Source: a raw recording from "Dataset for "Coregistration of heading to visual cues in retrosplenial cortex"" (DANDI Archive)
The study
The authors image calcium activity in posterior dysgranular retrosplenial cortex of awake, head-fixed mice inside a round, air-floated chamber with visual cues on its wall, to study how this cortex relates the sense of heading to visual landmarks. Local excitatory neurons, or axons arriving from anterodorsal thalamus or higher visual areas, are imaged.

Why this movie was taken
It is one of many recordings and was not chosen for what it shows. Male mouse SKKS092 (TITL-GCaMP6s, AAV-Syn-GCaMP6s in the anterodorsal thalamic nucleus); two-photon imaging of axons from that nucleus, though stray labelled cell bodies or dendrites may show. Brightening reports calcium rises. A motor turns wall and floor around the mouse (first rotation block, lit according to the protocol). Recorded heading is 160° at 0 s and changes about 29° every 1.5 s; full turns end at 18.7, 37.1 and 55.7 s. Cue positions were not recorded. Left: fluorescence. Right: dF/F against each pixel's 25th percentile, lightly smoothed, -29.6% to +376.4%. Pixels 1.09 µm; 150 frames, each averaging 4 raw frames, 0-59.6 s at an assumed 10 raw frames/s (the file states about 20). Sideways motion was corrected; focus shifts remain and can change the whole field.

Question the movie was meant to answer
Does calcium activity in these axons vary as the chamber turns, and if so, where and at which headings?

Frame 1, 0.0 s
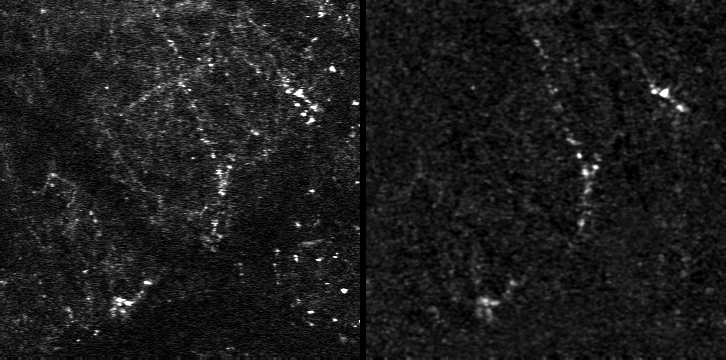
Axons from the anterodorsal thalamic nucleus carry the head-direction signal into the retrosplenial cortex. In other work, each of these thalamic neurons fires mainly while the head points in its own preferred direction, driven by vestibular and self-motion input and anchored to landmarks by vision. Spikes travelling down such an axon open calcium channels in its boutons, where calcium triggers glutamate release and GCaMP6s reports it, with a decay of around a second or more. Here the head is fixed and the room turns instead, so the rotation gives the mouse little vestibular signal, and the test is whether visual and other cues can still move activity from one set of axons to another.

At 160°, a few arbors are already active while most are near baseline. A long beaded fibre down the middle of the field has raised calcium along much of its length, so its boutons are probably sharing spikes from one parent axon. A bouton cluster at the upper right is strongest, and another at the lower left is weaker. Many boutons with bright resting fluorescence, such as those along the right side, show almost no dF/F, so that brightness reflects indicator content or resting calcium rather than firing now. One frame cannot show heading tuning; recurrence on later turns would support it.

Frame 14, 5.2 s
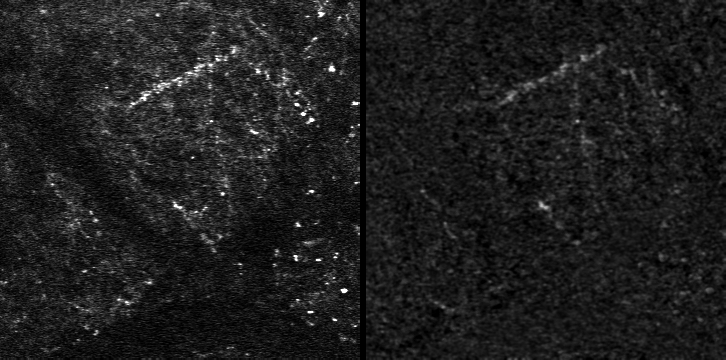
Activity has passed from one set of processes to others over about 100° of chamber rotation, as expected if different head-direction axons fire in turn. The starting trio (central beaded fibre, upper-right cluster, lower-left cluster) stays active to about 2.4 s, then weakens unevenly. The central fibre is near baseline by 3.6 s, while the upper-right boutons still hold about a quarter of their peak and decline to about 5 s with a time constant near 2 s, a pace compatible with GCaMP6s decay once spiking slows. Between 2.8 and 3.6 s a short bouton-bearing segment beside the lower end of that fibre becomes active, and it is now fading. The oblique process across the upper field, only faintly raised earlier, brightens along most of its length at 5.2 s, probably because spikes invade the whole branch; a stray dendrite is possible.

Tuning is not yet shown. Fine processes on the left change a little between 2.4 and 3.6 s, but the pattern of resting boutons and neuropil holds steady, so a large focus shift is unlikely to explain that switch. Recurrence at matching headings is the test.

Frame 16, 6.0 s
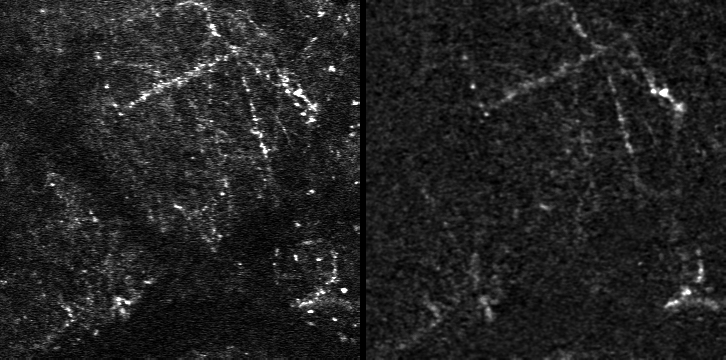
Calcium signal now appears in many widely separated processes within 0.8 s, while the chamber turns only about 15°. The upper-right boutons brighten sharply by 5.6 s and more by 6.0 s, as GCaMP6s would if spikes were still arriving. A long beaded fibre from the upper edge, which crosses the end of the oblique process, lights along its length, and processes in the lower right and lower left join in. Meanwhile the short segment near the old central fibre keeps fading, so activity is not rising everywhere.

Axons sharing a preferred direction could produce this, as could a brief arousal-related input. Several stretches were barely visible before, so a focus shift is the alternative. However, the upper-right boutons, the lower-left cluster and a curved lower-right process are already rising at 5.6 s, while resting boutons and neuropil still look unchanged, so the onset is more likely calcium; a smaller contribution from depth by 6.0 s remains possible. The upper-right group was also active at the start; its return over 100° later argues against one simple heading peak.

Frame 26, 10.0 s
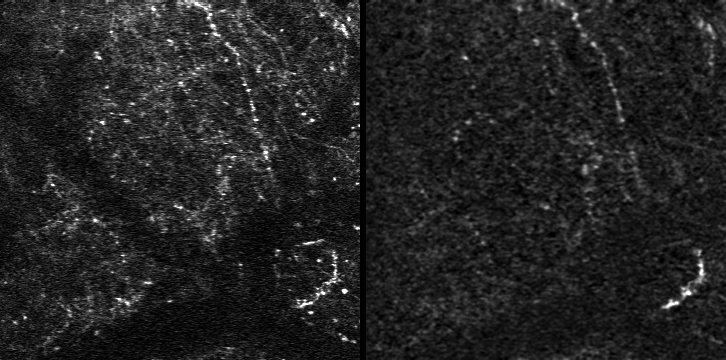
Activity narrows from many processes to two main ones as the chamber turns about 77°. The upper-right boutons stay strong to 7.2 s, then fall near baseline by about 9 s, compatible with spiking stopping and GCaMP6s decaying; the lower-left cluster fades slightly later. A curved, beaded process at the lower right dims by 8.0 s, then brightens sharply by 8.8 s and stays high. Nearby resting boutons keep their brightness, so renewed spiking is likelier than a focus change. The long fibre from the upper edge also dims, then strengthens along its length by 9.2 s, probably as spikes invade its boutons together.

Two smaller events accompany this. A large bouton at the right margin of the upper field brightens for about a second around 8.4 s, and the central fibre that was active at the start regains weak signal from 9.6 s, now at a heading near 350° rather than 160°. A short bright process near the curved one, missing at 6.0 s, is clear from 7.2 s, so focus probably shifted, and the oblique process's fading need not mean less calcium. Both strengthening processes were already active at 6.0 s, so a single narrow heading peak is not established.

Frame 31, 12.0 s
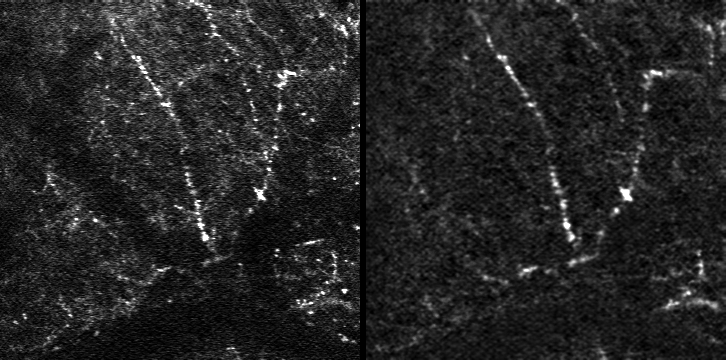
Calcium signal switches to another set of axons, abruptly, after about 40° more rotation. Two long beaded fibres, one down the middle and one bending down from the upper right, become strong along their whole visible length between 11.6 and 12.0 s, together with processes along the edge of the dark band where they converge. A large bouton on the right fibre, the same one that rose briefly around 8.4 s, and the lower part of the new central fibre were faintly raised at 11.6 s. That timing suits spikes invading all boutons of an arbor, either branches of one axon or several co-active axons; the convergence does not prove a junction. The curved lower-right process fades gradually from 10.4 s, compatible with spiking having slowed, and the upper-edge fibre weakens by 12.0 s.

The new central fibre is not the one active at the start: it runs roughly 30 µm away over most of its length, and the first fibre, weakly raised around 10.4 s, is back at baseline as this one lights. The handover is therefore between neighbouring axons, as expected if they prefer different headings. Focus probably shifted too: a new strand appears beside the curved process, and some right-hand boutons dim. The switch therefore may not be entirely spiking.

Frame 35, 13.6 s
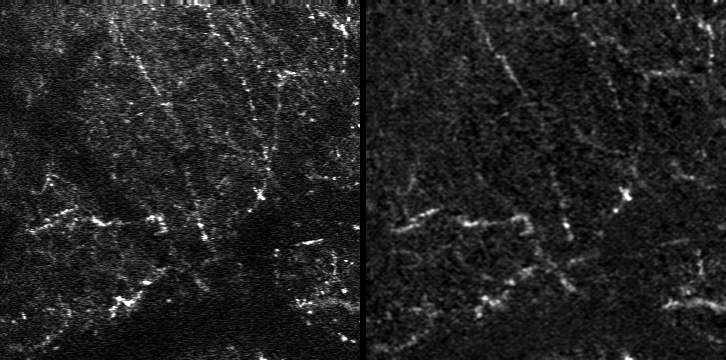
The two long fibres lose calcium over about 31° of further rotation, at a pace compatible with their spiking having slowed or stopped at around 12 s while GCaMP6s decayed. Their fading is uneven: the central fibre's middle dims before its lower tip, and the large bouton on the right fibre stays bright longest, perhaps because it clears calcium more slowly or stays better in focus.

A hooked process left of the central fibre then appears along its whole length between 13.2 and 13.6 s, while boutons along the dark band below it brighten from about 13.2 s. Spikes invading another arbor could do this. However, the hooked process was barely visible before, a short oblique segment crossing the band appears with it, and the smoother segments along the band give way to clumped boutons. Tissue movement that changed depth is therefore at least as likely, and the hooked process is weak evidence for heading tuning. The curved lower-right process remains raised, so its earlier fading was not a full shutdown.

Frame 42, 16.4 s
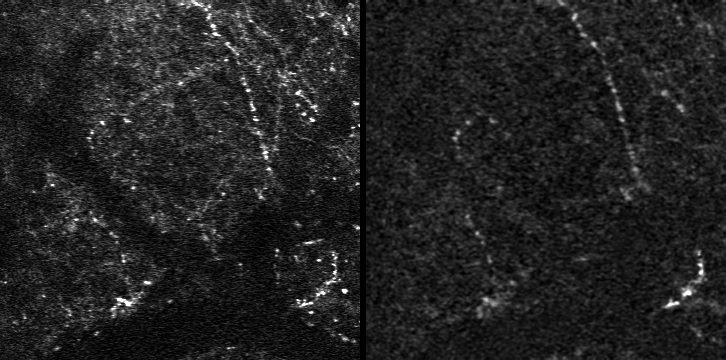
The calcium signal returns to two processes that were strong together around 9-10 s: the long beaded fibre from the upper edge and the curved process at the lower right. The curved process strengthens by about 14.4 s and the fibre by 15.6 s, and both stay high to the end of an interval in which the chamber turns about 54°. Elevation sustained for around a second or more, with beads bright along the whole fibre, suggests spikes keep invading its boutons. The two processes may carry similar signals, but their earlier joint episode began roughly 100° away, so a single narrow peak still does not fit.

The hooked process and its neighbours fade together by 15.2 s, while the central fibre falls close to baseline. Decay after spiking could explain this. Between 15.2 and 15.6 s the upper-right boutons and the lower-left cluster regain signal together, at a heading about 55° short of where they started, and two strings of boutons on the left appear. Calcium could rise in all of these, but resting boutons and neuropil change at the same moment, so focus has probably shifted again and the return of this group is weaker evidence of firing.

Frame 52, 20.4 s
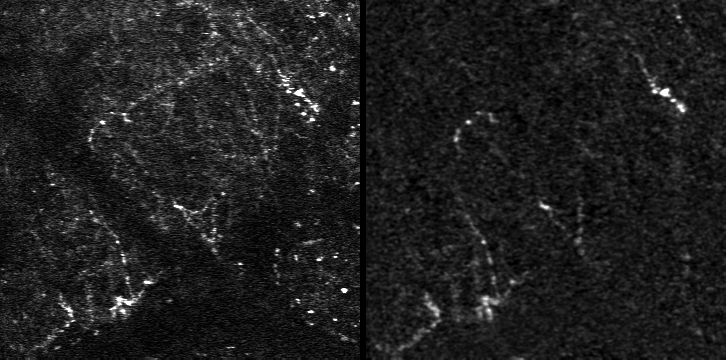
Just past one full turn, thalamic boutons active near the starting heading are active again. The upper-right boutons, weakly and unsteadily raised since 15.6 s, jump about fivefold between 20.0 and 20.4 s with the fibre entering them, and the lower-left cluster nearly doubles, probably as renewed spikes invade both arbors. Resting boutons and neuropil hold steady across this jump, which favours calcium over focus. The heading matches about 1.8 s, when both groups were active. This is the first recurrence supporting heading-linked firing, but it is one repeat. The central fibre of the starting trio stays at baseline, with only a short stretch near its lower tip faintly raised, and the upper-right boutons also fired at 5.6-7.2 s.

Over the preceding 77° or so, the upper-edge fibre and curved lower-right process lose calcium, nearing baseline by 19.6-20.0 s. Nearby resting boutons persist, so reduced spiking probably contributes. Focus also moves, especially around 18.4-18.8 s, when diffuse texture changes. A short process beside the dark band, which appears abruptly then, and a far lower-left branch, clear from 19.2 s, are therefore weaker evidence of firing.

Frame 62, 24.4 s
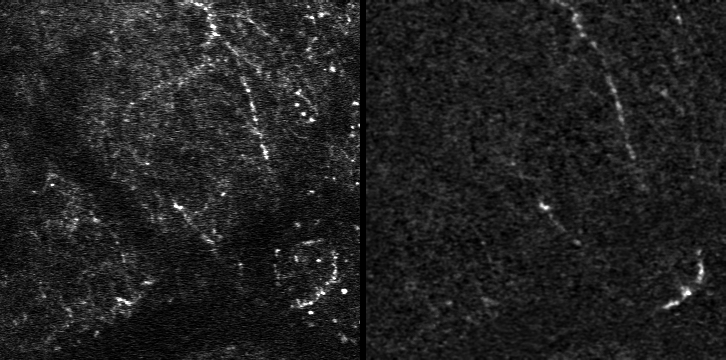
The thalamic axons hand activity over again: the arbor at the upper right falls silent while the upper-edge fibre and curved lower-right process become active together. The upper-right boutons stay strong to 21.2 s, then dim gradually to near baseline by 24.4 s, the largest bouton last, as expected when spiking slows and GCaMP6s decays. The upper-edge fibre shows beads near its entry by 22.4 s and is active well down its length by 23.2 s; the curved process appears at 23.2 s and strengthens by 23.6 s. Resting boutons around it persist, so renewed spiking is likely.

This is at least the third joint episode of this pair, suggesting shared input. Both were also active at 6.0 s, near this heading, but the upper-right boutons brightened then and are fading now, so heading alone does not explain them.

The lower-left cluster also fades, but the far branch's abrupt loss by 21.2 s and later texture changes on the left suggest focus shifts contribute there. The short process beside the dark band stays raised throughout about 77°, so it shows no narrow tuning.

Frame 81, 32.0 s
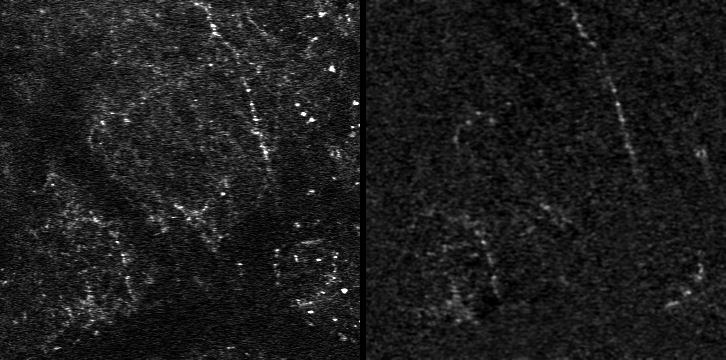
The upper-edge fibre and curved lower-right process lose signal and regain it together, but at headings that do not match the first turn. Both decline smoothly from about 24.4 s and are nearly absent by 27.6-28.0 s, a heading matching about 9.5 s, when they were strong. They return by 29.6 s, peak near 30.4 s (matching about 12 s), then weaken. The slow, smooth fall suits calcium decay. Their return straddles an abrupt change in resting boutons and neuropil at 29.2 s, and the oblique process flashes up at 25.6 and 29.6 s, so depth shifts probably sharpen their pairing, and my earlier inference of shared input is not secure.

The large bouton on the right fibre brightens at 26.8 s and decays over the next second and a half. That heading, about 320°, matches 8.4 s, when the same bouton rose, so this is a possible heading-linked recurrence, although background texture also changes around 26.4 s. The central fibre of the 12.0 s pair stays at baseline when that heading returns at 30.4 s. The short process beside the dark band stays raised to about 30 s, then dims. On the left, a small arch and a curved string of boutons are raised from 30.0 s, as they were around 20 s; the hooked process of 13.6 s does not return at its heading.

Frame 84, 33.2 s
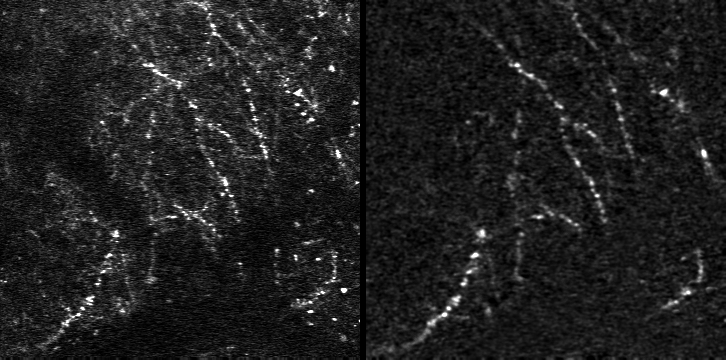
Many thalamic axons gain calcium signal together within about 0.8 s, while the chamber turns only about 15°. At 32.4 s the upper-edge fibre, the curved lower-right process and the left-hand arch are fading. By 32.8 s a beaded chain at the lower left, a long beaded strand that crosses the line of the oblique process, its side branch, and a bouton at the right edge have appeared; by 33.2 s they are stronger and the upper-right boutons have joined them. The oblique process itself stays near baseline. Signal rising along whole strings of boutons suits spikes invading several arbors, and an arousal or movement-related input could recruit them together.

This resembles the 6.0 s surge in its breadth, but lies about 170° away in heading and recruits a mostly different set, sharing chiefly the upper-right boutons, the upper-edge fibre and the curved process. It is therefore not one population firing again. Depth change is the alternative, since several strands were nearly invisible before. Resting boutons and neuropil stay about as similar across this onset as at quiet times, however, so calcium is the likelier main cause, with some small shift in the central field possible.

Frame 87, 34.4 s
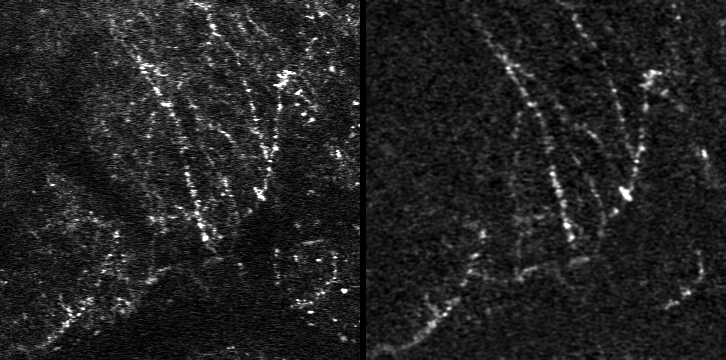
The signal passes abruptly to the central fibre and the right-hand fibre with its large bouton, the same pair that lit up at 12.0 s, during about 23° of rotation. Both are absent or only weakly raised at 34.0 s, then strong along most of their length at 34.4 s, which a burst invading both arbors could produce. Yet this heading corresponds to about 16 s, roughly 75° past their first episode, and they stayed quiet when that earlier heading recurred, so a fixed preferred heading fits poorly.

Processes along the dark band's edge appear with the pair, as they did at 12.0 s. Tissue movement bringing one depth back into focus could do that, but here resting boutons and neuropil across the field do not change between 34.0 and 34.4 s, and they differ from their pattern at 12-13 s. The joint rise is therefore more likely spiking in these arbors, and the 12.0 s switch, though it came with a focus change, was probably partly spiking too.

The strands and upper-right boutons of the 33.2 s surge weaken by 34.0 s, before this switch, compatible with calcium decay; the lower-left chain fades unevenly, keeping its lower end.

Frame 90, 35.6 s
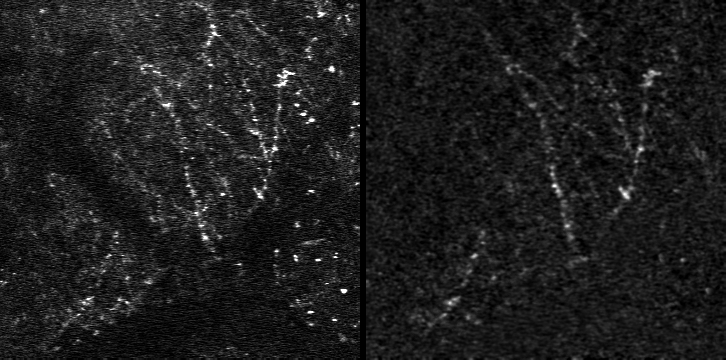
The central and right-hand fibres lose calcium signal over about 23° of further rotation, compatible with their spiking having slowed and GCaMP6s decaying. Both are still strong at 34.8 s, then dim through 35.6 s while keeping the same course and bouton pattern, which favours falling calcium over simple loss of focus. The large bouton and the beads on the lower central fibre outlast the upper stretches, much as in the 13.6 s decline, perhaps because they started brightest or clear calcium more slowly.

Other processes drop sooner: the curved lower-right process and the bouton at the right edge are nearly gone by 35.2 s, as are most of the smooth segments along the dark band. The strand diverging from the upper central fibre is the long one from the 33.2 s surge, still fading on its own course; it stands out only because the fibre's top end dims beside it. Resting boutons stay in view, so no depth shift is needed to explain these declines. This brief episode, like the one at 12.0 s, looks like a transient burst, but their differing headings still argue against fixed tuning.

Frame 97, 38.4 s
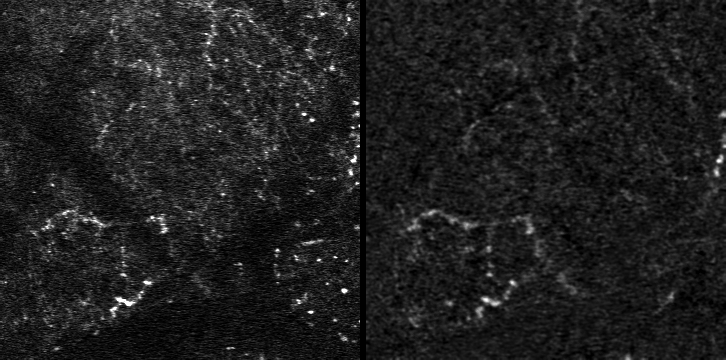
Thalamic activity leaves the two long fibres and appears in processes at the lower left over about 54° of rotation. The central and right-hand fibres keep fading on their old courses to 36.8 s, the large bouton among the last, as expected from GCaMP6s decay. A lower-left bouton cluster rises from about 36.4-37.2 s and is strongest at 38.4 s, suggesting renewed spiking. It overlaps the cluster active at 0 and 20.4 s, so its return near the end of this turn gives some support to heading-linked firing. However, the lit boutons now extend up along the dark band much as they did at 13.6 s, about 125° away, and the upper-right boutons, which usually rise with the cluster, stay quiet.

A vertical row of boutons and an arching process are bright by 37.6 s, and the arch weakens by 38.4 s. The hooked process and boutons at the right edge emerge at 38.0-38.4 s. Spikes could invade each, but fine texture on the left and in the upper field also changes modestly, so depth shift may contribute, though lower-right resting boutons persist. The hooked process appears to be the one seen at 13.6 s, again in company with this extended cluster, so the two may be linked by shared firing or by a shared depth rather than by heading.

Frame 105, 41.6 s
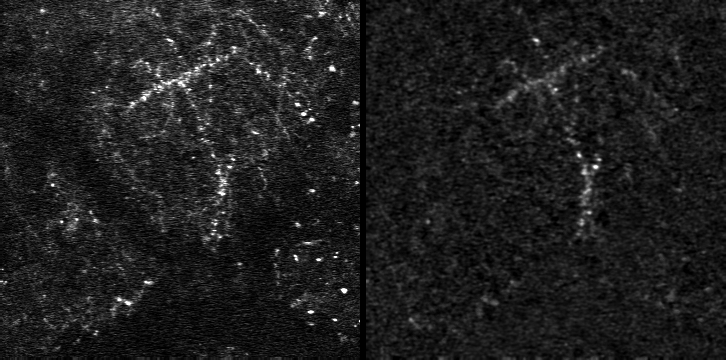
Thalamic activity passes from the lower-left arbors to a central beaded fibre over about 62° of rotation. The arching process and right-edge boutons fade by 39.6 s and the lower-left cluster more slowly, compatible with spiking slowing while GCaMP6s decays. The central fibre, near baseline at 38.8 s, is strong along its length by 39.6 s, as if spikes had invaded its boutons together. It follows bead for bead the course of the fibre active at the start, and is not the neighbour that fired at 12.0 and 34.4 s.

That heading matches about 2.6 s, when this fibre's first episode was fading, and the oblique process again follows, strengthening from 40.8 s (matching about 4 s; first strong at 5.2 s). This partial repeat supports heading-linked firing, but the fibre stayed silent when the heading passed at 21 s, it was weakly active around 10 s at a very different heading, and the upper-right boutons stay quiet.

The central fibre falls to about half at 41.2 s, then more than recovers within 0.4 s. Renewed spikes are the likeliest cause, because resting boutons and neuropil hold steady across that step.

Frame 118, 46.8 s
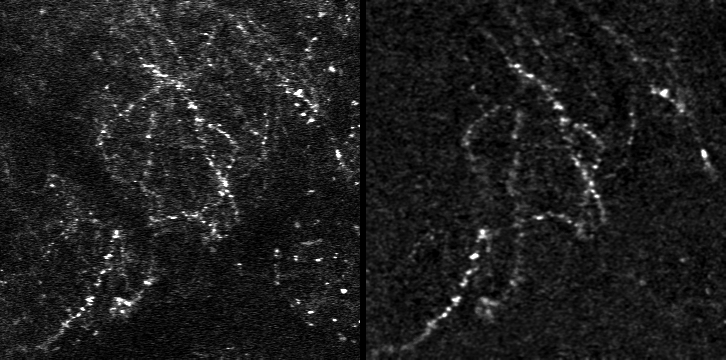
The central fibre's arbor holds raised calcium for over 4 s, across about 85° of rotation. It strengthens along its length by 42.4 s, peaks again at 45.2 s, and is still raised at 46.0 s, so spikes probably keep arriving. At most matching headings in the first turn it was near baseline, so the partial repeat at 39.6 s does not extend to a stable heading range.

Another group comes and goes around it. The lower-left beaded chain, the right-edge bouton, a segment across the dark band, and the long beaded strand with its side branch beside the central fibre rise together by 42.4 s, weaken or vanish by 45.2 s, and return at 46.4-46.8 s with the upper-right boutons. The arching process peaks between these episodes.

This is largely the set that surged at 33.2 s, now firing twice more at headings about 175° and 100° away from it. Their rises and falls match from episode to episode, while resting boutons and neuropil stay unusually steady throughout, so shared spiking is likelier than a recurring depth shift. They could be one branching axon, several axons with a common preference, or arbors recruited by arousal; the spread of headings argues against one fixed landmark-locked peak.

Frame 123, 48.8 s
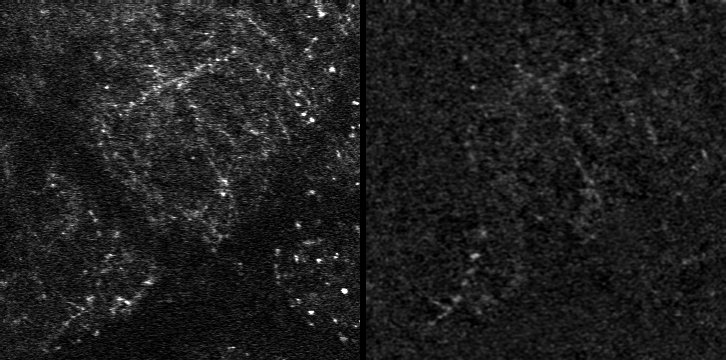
The widespread surge ends: separate thalamic arbors lose calcium signal together while the chamber turns about 38°. The lower-left chain, the long beaded strand crossing the oblique process, its side branch and the segment over the dark band all weaken progressively from 47.2 s and are down to about a third of their peak by 48.8 s. They keep their course and bouton pattern as they dim, with a time constant near 1.5 s, compatible with spiking having slowed around 47 s and GCaMP6s decaying. The right-edge bouton stays bright to 48.0 s, then drops quickly. A shared input that ended for all of them could explain the common timing.

The oblique process stands out in fluorescence from 47.6 s with little dF/F, mainly because it is a resting process left visible as its neighbours dim. Right-hand resting boutons persist and background texture is little changed, so any depth shift here is small.

No group takes over. These headings match about 9.7-11.7 s, when the curved lower-right process was active, yet that region shows no raised calcium now, further weakening any fixed heading preference there.

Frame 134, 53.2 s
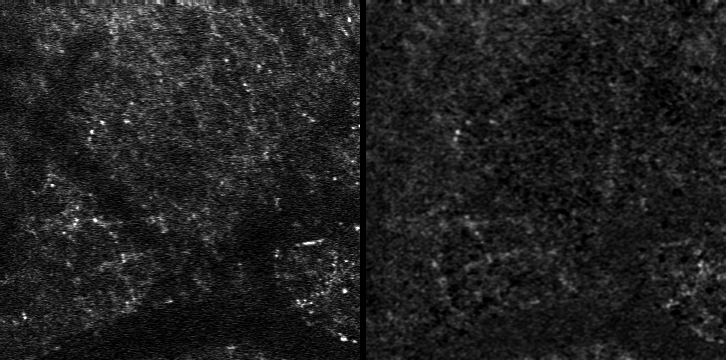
The imaged thalamic axons are largely quiet over about 85° of rotation, and the late changes look more like tissue movement than spiking. The last traces of the surge, including the lower-left chain, are gone by 49.6 s, in keeping with calcium decay. Until 51.6 s only weak signal remains: a few boutons near the central fibre's old course and a short lower-right segment, perhaps from sparse spikes. The right-hand resting boutons stay visible, so complete loss of that plane cannot explain the quiet there. At matching headings, earlier turns had strong episodes in the central, upper-edge and curved processes; none clearly repeats, which weakens fixed tuning further.

Between 51.6 and 53.2 s the oblique process and many right-hand resting boutons vanish, while boutons appear on the left and fine puncta at the lower right. Even the lower-right landmarks partly change, so depth probably shifted substantially; the new dF/F is poor evidence of firing, and silence at 53.2 s cannot be judged for axons now out of focus.

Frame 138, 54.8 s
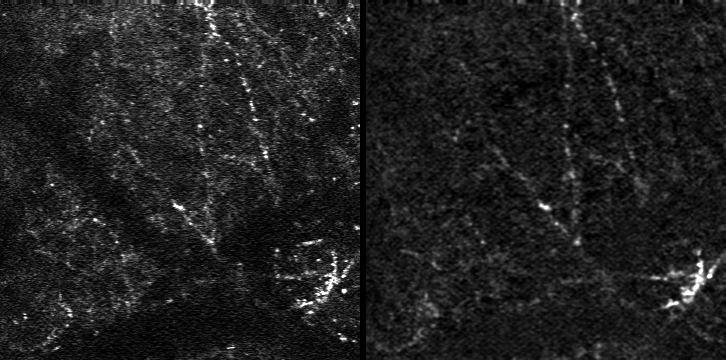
Several thalamic arbors regain calcium signal together, most strongly the curved lower-right process, during about 31° of rotation. A bouton-like swelling beside the dark band and a thin horizontal process entering the lower-right group appear at 54.0 s. By 54.4 s a beaded fibre descending from the upper edge emerges, and by 54.8 s a straight vertical fibre down the middle joins it, on a different course from either central fibre seen before. Many right-side resting boutons return at 54.4 s, so tissue moved back toward its earlier depth, supporting the view that the preceding quiet was partly loss of focus. They begin to dim again by 54.8 s, so the plane is still unsteady.

The curved process is less easily explained that way: its beads are already in view at 54.4 s, when focus was best, then brighten further in place by 54.8 s, as if a burst of spikes were loading its boutons with calcium. The extra branches that widen it at 54.8 s, not seen in its earlier episodes, probably come from the changed depth. This heading matches about 17.7 and 36.2 s, when the process was fading and then silent, so a fixed heading preference still fits poorly.

